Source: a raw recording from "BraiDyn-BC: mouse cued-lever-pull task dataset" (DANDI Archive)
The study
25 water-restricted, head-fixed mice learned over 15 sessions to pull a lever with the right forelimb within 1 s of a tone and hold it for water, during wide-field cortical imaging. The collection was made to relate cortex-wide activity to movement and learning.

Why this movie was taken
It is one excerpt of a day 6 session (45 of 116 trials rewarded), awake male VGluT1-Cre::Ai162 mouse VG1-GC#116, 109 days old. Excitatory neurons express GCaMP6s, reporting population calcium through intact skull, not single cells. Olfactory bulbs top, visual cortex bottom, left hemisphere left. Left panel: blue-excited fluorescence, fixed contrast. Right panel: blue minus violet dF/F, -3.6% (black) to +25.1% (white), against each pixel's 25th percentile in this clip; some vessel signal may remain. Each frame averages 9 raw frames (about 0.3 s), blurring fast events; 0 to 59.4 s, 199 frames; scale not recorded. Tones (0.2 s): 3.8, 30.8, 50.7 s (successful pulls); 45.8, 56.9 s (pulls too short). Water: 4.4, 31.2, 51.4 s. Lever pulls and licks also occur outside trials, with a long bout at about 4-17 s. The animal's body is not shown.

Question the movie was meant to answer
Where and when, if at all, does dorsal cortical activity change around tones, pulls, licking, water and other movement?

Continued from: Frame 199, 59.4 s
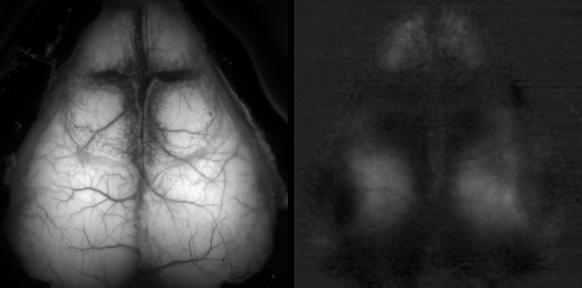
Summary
Dorsal cortex combines thalamic, callosal and local input. When its excitatory neurons fire, calcium brightens GCaMP6s, which dims over about a second once firing stops. Here the two hemispheres mostly rose and fell together, with mirrored central somatosensory-parietal territories as the main hub. They were modestly active before any tone, then recruited broadly with the first tone, licks and pull (4.2-5.1 s). Activity narrowed centrally during the long pull-and-lick bout, surged uncued from the left (13.5-15.6 s), spread to visual cortex as pulling paused (16.8-17.1 s) and quieted by 21.0 s as a shorter pull bout ended. Central activity then rose with self-paced pulls (23.4, 27.3, 39.3, 42.6 s) and sank when the mouse was still (22, 37, 45, 50, 56 s). The later tones at 30.8, 45.8, 50.7 and 56.9 s were each followed by a bilateral rise, with or without water, that narrowed to central territories. The olfactory bulbs followed their own course, highest from about 12 to 25 s.

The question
The movie answers this partly. All five tone trials were followed within about a second by bilateral somatosensory and lateral frontal activity, frontal being strongest in the first and third and weaker in the others. Water was not required. The lever and lick sensors show that licking began 0.1-0.2 s after each tone and 0.2-0.6 s before the pull; frontal and orofacial cortex generally rose about one 0.3 s frame before central cortex, and at 51.0 and 57.3 s cortex was rising before the lever moved. The best general correlate is movement: after 20 s, central signal followed the load sensor closely in both hemispheres (correlation 0.91 over 2 s averages), while visual cortex did not. Clips of the same mouse on day 1 (0.81-0.85) and of another mouse (about 0.9) behaved alike. Left leads at 4.5 and 46.5 s fit right-forelimb feedback, but the fifth trial lacked a lasting one. Larger uncued activity (15.3 s) and smaller uncued rises with self-paced pulls show that the pattern is not cue-specific. Tone, licking, pull and feedback still overlap too closely to separate. The early sinus flares began with licking, before or as the lever moved, and probably reflect venous blood change or small axial movement, not firing.

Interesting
First, visual cortex became active as somatosensory cortex quieted, without a task cue (40.5-41.7, 49.2-50.4 s), and also after the long bout ended (17.1 s), though its left peak (18.6 s) fell in renewed pulling. It could mark a switch from body-driven to visual or resting states. I am moderately sure of the pattern, not its cause; pupil and eye tracking, with recordings in darkness, would test it.

Second, the bulbs dissociated from cortex, staying elevated as cortex quieted at 21.0 s and sinking deeply in still periods before movement (36.3-37.5, 44.4-46, 55.8-57 s), then recovering within about a second or so of movement resuming. Breathing may slow at rest and quicken with movement. I am confident of the dissociation, but blood could contribute; nasal airflow recording and a calcium-insensitive fluorophore would separate these.

Third, lateral foci faded while central cortex held or grew after pull-and-lick bouts with and without water (31.5-34.5, 38.4-39.3, 46.8-47.4, 51.9-54.0 s). This may be an orofacial-to-limb or postural sequence, as licking led pulling in the tone trials, or an internal wave. Confidence is moderate for the order and low for the cause; whisker and limb video, sensory mapping and local silencing across many trials would test it.

